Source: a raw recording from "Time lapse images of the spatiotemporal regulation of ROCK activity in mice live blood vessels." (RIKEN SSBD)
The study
Subcutaneous arterioles of living mice were imaged by two-photon microscopy before and after focal laser ablation, a model of vasospasm. Mice carried FRET sensors for ROCK, ERK or PKA, or a smooth-muscle calcium sensor; some were given drugs.

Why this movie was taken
It is one of several PKA-sensor ablation recordings; no drug is listed. Top: grey, total sensor fluorescence (structure, not activity); blue, second-harmonic signal of collagen or striated muscle (inferred). Bottom: FRET/CFP ratio relative to baseline, blue 0.8 to red 1.3 (higher = more PKA activity), dim where signal is weak, grey where a detector saturated. The sensor is in many cell types; the ratio is uncalibrated and unreliable in burned tissue and flowing blood. Focus or cell changes can shift it by several percent. One optical plane, no motion or focus correction; field 145 x 36 µm, 0.284 µm/pixel. 39 frames, 5.01 s apart, 0 to 190 s. Frames 1-10 are baseline; 11-14 are black, with no images. Ablation is inferred to fall in this pause, exact moment unknown; imaging resumes at frame 15 (70 s).
Question the movie was meant to answer (inferred): do the vessel's shape and the PKA sensor ratio change after focal laser ablation, and if so where and when?

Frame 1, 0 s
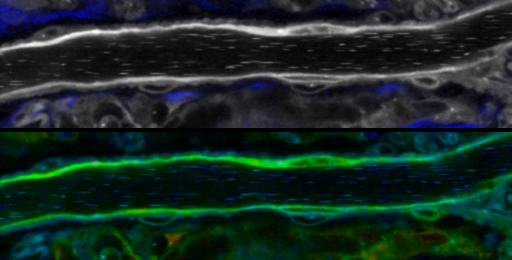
The movie shows a small arteriole in living mouse skin, cut lengthwise. Its thin wall, an endothelial lining wrapped by smooth muscle, holds open a lumen about 12 µm wide. Smooth muscle sets that width: calcium drives myosin phosphorylation and contraction, and ROCK sustains it by inhibiting myosin phosphatase. In other work, cAMP acting through PKA opposes this in smooth muscle, lowering calcium and restraining RhoA/ROCK [PMC5344336], while in endothelium PKA can support nitric oxide production and barrier function. Focal laser injury, used here to model vasospasm, will test whether PKA activity changes as the vessel's shape does, and in which part of the wall.

For now the arteriole is open and perfused: the lumen is smooth-walled with no local constriction, and blood cells pass fast enough to be smeared into short streaks during scanning. Cell bodies with dark, probably nuclear, centres bulge outward from the lower wall; they could be smooth muscle or adventitial cells. A thicker cell body lies in the upper wall. At this resolution endothelium and muscle cannot be cleanly separated. Collagen or striated muscle gives the patchy second-harmonic signal outside.

The PKA ratio is mid-scale along most of the wall, somewhat lower toward one end and in several outer cells. One frame cannot say whether that difference reflects kinase activity.

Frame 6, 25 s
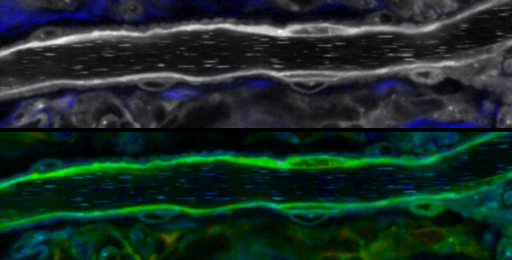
The uninjured arteriole is adjusting its calibre. Its lumen is about 1 µm wider at 10-15 s, with a thin, smooth wall, then narrows by 25 s from about 13 to 10 µm on average, when the wall looks thicker and more wavy on its lumenal and outer faces. Both walls move inward, most clearly toward the end where the vessel bends, which loses about 5 µm, while the neighbouring collagen or muscle patches stay nearly in place, so a shift of the whole field is unlikely to explain it. Probably this is vasomotion, with smooth muscle relaxing and then shortening as its calcium fluctuates; in awake mice, ear arterioles show calcium-linked calibre swings of comparable proportion [PMC4188025]. A pressure change or out-of-plane movement of the vessel could look similar. Blood still streams along the whole segment.

The PKA ratio keeps its pattern and changes by only about 0.01-0.02 as the wall thins and thickens. That is too small to separate kinase activity from changes in wall thickness or focus. Any later injury effect must exceed this resting variation.

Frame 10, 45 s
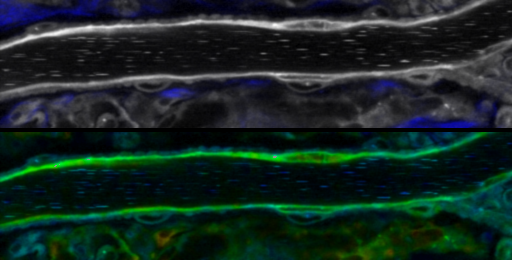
The arteriole has relaxed again, completing roughly one widen-narrow-widen cycle in about 25 s. It stays narrow at 30 s, opens mostly by 35 s, and remains wider through 45 s. The lumen regains about 2-3 µm on average, and 4-5 µm near the bend, where the upper wall moves outward while the collagen or muscle patches beyond the lower wall hardly shift. The wall also thins and loses much of its waviness, as expected when smooth muscle lengthens and pressure stretches the lining. This return strengthens the case for vasomotion, probably driven by falling smooth-muscle calcium, though one cycle cannot establish a rhythm or exclude a pressure fluctuation.

PKA activity shows no clear matching change: the wall ratio stays mid-scale, lower toward the bend, and varies by no more than about 0.02 as the wall thins. Relaxation without a clear PKA rise suggests that a large PKA swing is not needed here, although a small or local one could be missed. Blood still flows freely in this last baseline image.

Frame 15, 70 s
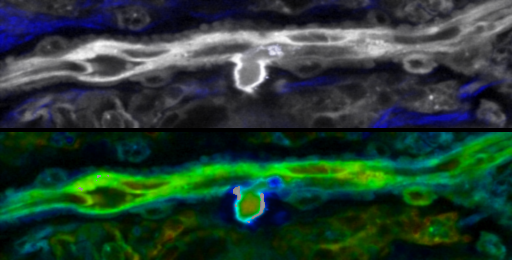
The arteriole has gone into spasm around a focal injury. Its lumen, about 12-13 µm wide at 45 s, is nearly closed, with only narrow dark pockets that could be residual lumen or nuclei of bunched cells. The wall is much thicker, as expected when smooth muscle shortens and endothelium folds inward. Narrowing spans the whole segment, far exceeding the earlier vasomotion. Injury probably raised smooth-muscle calcium, with ROCK possibly sustaining force, although pressure loss could contribute to collapse. The tissue outside no longer matches its baseline pattern, so the plane has also moved and may exaggerate the wall's thickness. Blood streaks are gone, so flow here has probably fallen sharply or stopped.

A bright-rimmed pocket about 9 µm across protrudes from the lower wall, probably burned wall or coagulated blood and plasma at a breach. Its ratio cannot report PKA.

Away from it, the wall's PKA ratio is about 0.02-0.07 higher than at baseline, beyond its resting variation, and a cell beside the lower wall near the bend has gone from about 0.99 to 1.06, while several outer cells remain low. PKA may be rising, but bunching and the changed plane could contribute. The imaging pause hides which came first.

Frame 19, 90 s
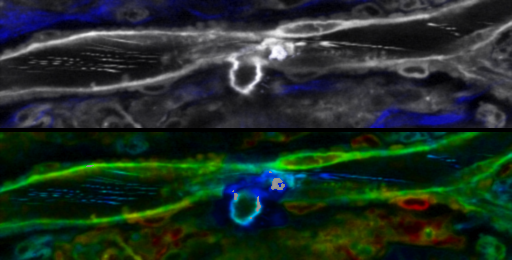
The arteriole reopens within 20 s, while the injury site stays narrowed. It is still collapsed at 75 s. The branch toward the bend opens by 80 s, and the opposite side widens slowly, then abruptly between 85 and 90 s, doubling from about 6 to 12 µm, with fast blood streaks. This sequence suggests smooth muscle losing force while returning pressure distends the wall and unfolds the lining. Thin streaks beyond the lesion suggest that blood passes through a small channel beside a growing bright clump, probably coagulated material or platelets. The burned pocket loses its contents as flow returns.

PKA activity probably rises outside the lining. The ratio climbs in the outer row of rounded profiles, probably smooth muscle cut across, in the tissue beyond the lower wall, and strongly in a cell beside that wall, which goes from about 1.06 at 70 s to 1.20 at 85 s, before full reopening. The bright inner layer, probably endothelium, rises less, by about 0.05 at most. cAMP/PKA could therefore aid relaxation, but timing alone cannot show cause, and the moving wall may shift the ratio.

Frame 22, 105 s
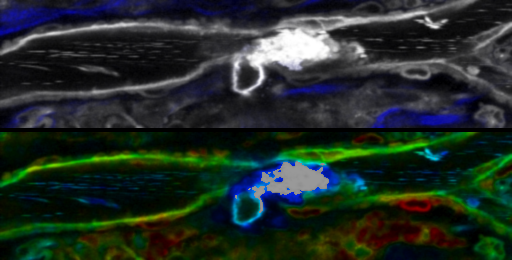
A haemostatic plug is building at the injury while the arteriole on either side keeps dilating. The clump expands by 95 s, then spreads both over the mouth of the burned pocket and toward the bend, reaching over 20 µm long by 105 s. This growth without a matching burn expansion favours platelets sticking to damaged wall and to each other over coagulated debris. Elongation toward the bend may follow blood flow.

Blood slows at 95 s, when individual bright bodies, probably platelets, are resolved; fine streaks return on both sides by 105 s. Some blood therefore probably still bypasses the plug, perhaps outside this optical plane. Away from the bend the lumen widens from roughly 12 to 16 µm, consistent with further smooth-muscle relaxation or pressure upstream of a partial obstruction. A side branch beyond the lesion also shows an open lumen holding a bright body by 105 s; it may have reopened or moved into the plane.

The PKA ratio stays high in the cell beside the lower wall and rises in outer cells near the lesion and surrounding tissue; beside the lesion the thinning lining also gains a little, but less. Sustained PKA activation is plausible. The plug is mostly saturated; its readable fringes are as low as the flowing blood, so nothing here suggests raised platelet PKA.

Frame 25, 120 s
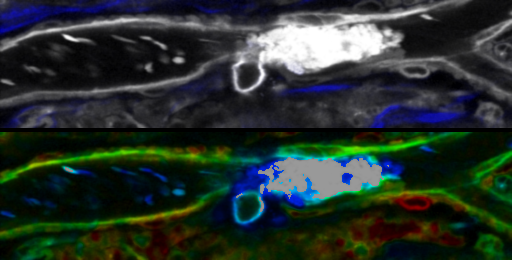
The platelet plug, as it probably is, has extended along the arteriole and now nearly fills the lumen in this plane. Its leading edge advances quickly toward the bend by 110 s as a loose cluster of small bodies, then fills in by 115 s and advances little more by 120 s, so its dense core grows from about 21 to 35 µm. Recruitment from blood at its tip, followed by packing, fits platelets activating one another better than spread of the burn, whose pocket barely changes. The readable newly joined material still has the low ratio of flowing blood, as expected of fresh arrivals.

Flow becomes unsteady: streaks thicken at 110 s, sharpen at 115 s, then by 120 s bright bodies are resolved while few appear beyond the plug. The plug probably obstructs flow intermittently, although some may still pass outside this plane.

The lumen away from the bend reaches about 16-17 µm, so no renewed spasm follows. The PKA ratio stays high in the cell by the lower wall and rises modestly along that wall on both sides. This fits continued cAMP/PKA signalling, but focus or wall stretch could contribute.

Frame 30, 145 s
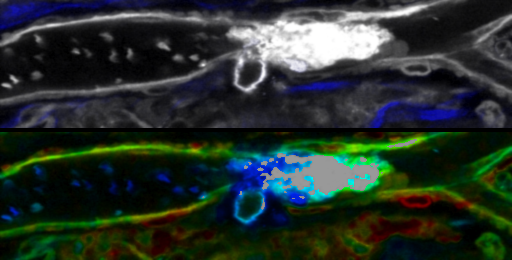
The plug now adds bulk mainly on its face away from the bend. A loose tuft forms there along the upper wall by 135 s and persists, extending about 5 µm, while the opposite tip stops advancing and pulls back about 3 µm. Platelets probably join where blood arrives from that side, as the tip packs or sheds loose cells. Beside that tip, against the lower wall, faint rounded bodies a few micrometres across persist. They could be swollen platelets, since platelets in aggregates can balloon [PMC5459805], or captured leukocytes.

Flow has slowed: rounded bodies, probably platelets, are resolved in the wide segment, while few appear beyond the plug. Some blood probably still leaks past, but the obstruction looks more complete. The upstream lumen stays at about 16-17 µm, so the muscle remains relaxed or held distended by backed-up pressure.

The PKA ratio stays high in the cell by the lower wall and along the outer edge of that wall away from the bend, where it rises only slightly further; the inner lining is steady. This supports sustained PKA activity in outer, possibly smooth-muscle, cells, though stretch could contribute. Readable parts toward the plug's tip climb from about 0.9 to 1.0 while arriving bodies and the plug's other end stay near 0.83. Platelet PKA may be rising in the older tip, but adjacent saturation makes this tentative.

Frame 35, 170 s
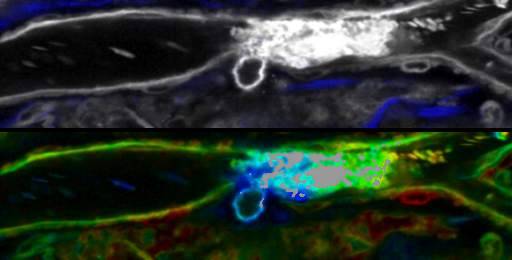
The plug begins to loosen on its downstream side. Its tip first advances about 2 µm by 155 s, then becomes more granular, and by 165-170 s small bodies trail from it along the upper wall toward the bend. Blood probably forces a leak there and pulls off weakly attached platelets, though passing cells could be catching at the edge. The dense core stays in place.

Flow remains unsteady upstream: bodies streak at 155 s, are resolved at 160-165 s, then streak again at 170 s, fewer in number. The lumen stays wide, so the muscle does not return to spasm.

The PKA ratio remains high in the cell by the lower wall and along that wall's outer edge. It also rises to about 1.07 at the plug's tip, and the trailing bodies read about 1.15, against roughly 0.8-0.9 for most bodies upstream. The trailing bodies are of similar brightness to those and unsaturated, so saturation alone cannot explain the difference. Platelets may therefore gain PKA activity after joining the plug. In other work prostacyclin, acting through cAMP and PKA, makes formed platelet aggregates shed under flow [PMC5514131], so PKA could help loosen the tip; the uncalibrated ratio and unidentified cells keep this a guess.

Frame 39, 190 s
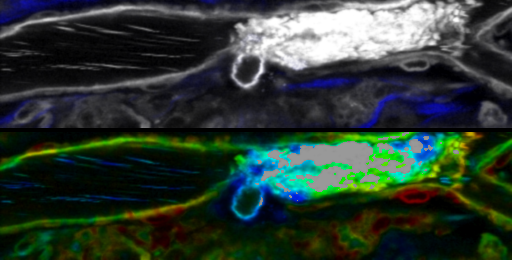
The plug surges toward the bend as faster blood delivers new material. Its tip changes little until 175 s, breaks into a loose cluster at 180 s, then fills in, so the clump with its loose front reaches about 62 µm by 190 s, up from about 45, and its dense core about 50 µm. Upstream bodies become long streaks as this happens, and fine streaks slip past the tip beside the lower wall. Renewed flow through a leak probably brings platelets that stick and pack, so loosening of the tip was at most brief and led into growth.

Low-ratio material, like the upstream blood, appears along the upper wall and then near the tip, behind higher-ratio bodies that read about 1.1. Fresh platelets may be joining behind older ones whose PKA activity has risen, or been carried past them; the saturated core cannot be read.

The upstream lumen stays wide, within about 1 µm, and spasm does not return by the last frame. PKA activity probably remains raised in the cell by the lower wall and outer wall cells, consistent with supporting relaxation, though not proof that it caused it. In the tissue near the bend the ratio slips to about 1.1 as its signal dims, so a shifting plane may contribute.

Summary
Smooth muscle sets an arteriole's width: calcium and ROCK drive contraction, which cAMP/PKA opposes in other work. Here the arteriole first carried fast blood through a lumen about 12 µm wide, narrowing and widening by 2-3 µm (about 5 µm near the bend) between 10 and 45 s, probably vasomotion. By 70 s, after the imaging pause, the injured segment had collapsed and flow had probably nearly stopped. It reopened between 80 and 90 s, first toward the bend, then on the opposite side, which widened to about 16 µm by 105 s and stayed wide. The wall beside the burn remained drawn inward. Meanwhile a bright clump, probably platelets, grew from the injury to a core of about 21 µm at 105 s and 35 µm at 120 s and, after a pause and brief loosening, to about 50 µm at 190 s, or 62 µm with its loose front. Flow alternated between slow and fast, so the clump probably obstructed it only partly. The PKA ratio rose in outer cells as the vessel reopened and remained high, while the inner lining rose less.

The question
The movie answers this partly. Shape clearly changes: the vessel is open at 45 s, collapsed along the whole imaged segment at 70-75 s, reopened by 90 s, and then wider than baseline away from the lesion. The sensor ratio also changes, most convincingly in the cell beside the lower wall toward the bend: about 1.0 throughout baseline, 1.06 at 70 s, 1.20 at 85 s, before full reopening, and near the top of the scale from 150 s. The outer edge of the lower wall away from the bend rises as much, from about 0.95 to 1.3; nearby tissue also rises, by about 0.15, then slips back partly. The lining gains only about 0.05-0.15, against 0.02 of resting variation. The pause hides the onset of both responses. Three other ablation recordings of this set also narrow and at least partly reopen, but none is an unablated control. Moving walls, a plane that changed during the pause, saturation and the lack of a PKA inhibitor leave the cause, and some of the ratio rise, uncertain.

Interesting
1. One cell beside the lower wall responds more strongly than the adjoining lining, and the rise lasts to the end. It could be smooth muscle or an adventitial cell receiving a cAMP-raising signal such as prostacyclin or adenosine. I am fairly sure of the ratio rise, unsure of the cell's identity. Test with cell-specific sensors, a phosphorylation-dead sensor and cyclooxygenase or adenosine-receptor blockers.

2. The plug grows in bursts, and its last surge coincides with faster upstream flow. Blood may both deliver platelets and rearrange the tip. I am moderately confident, from few events in one plane. Test with platelet labelling, volume imaging and controlled flow, with and without P2Y12 blockade.

3. Readable parts toward the plug's downstream tip climb from about 0.88 at 115-120 s to 1.07 at 170 s, and unsaturated bodies trailing from it then read about 1.15, against roughly 0.8-0.9 for most bodies of similar brightness upstream. Platelet PKA could rise after aggregation and help the tip shed, as prostacyclin makes platelet aggregates do in other work [PMC5514131]. I am fairly sure of the difference, but unsure that it is kinase activity or that all these bodies are platelets. Test at lower detector gain with platelet-restricted and phosphorylation-dead sensors and a prostacyclin-receptor antagonist.

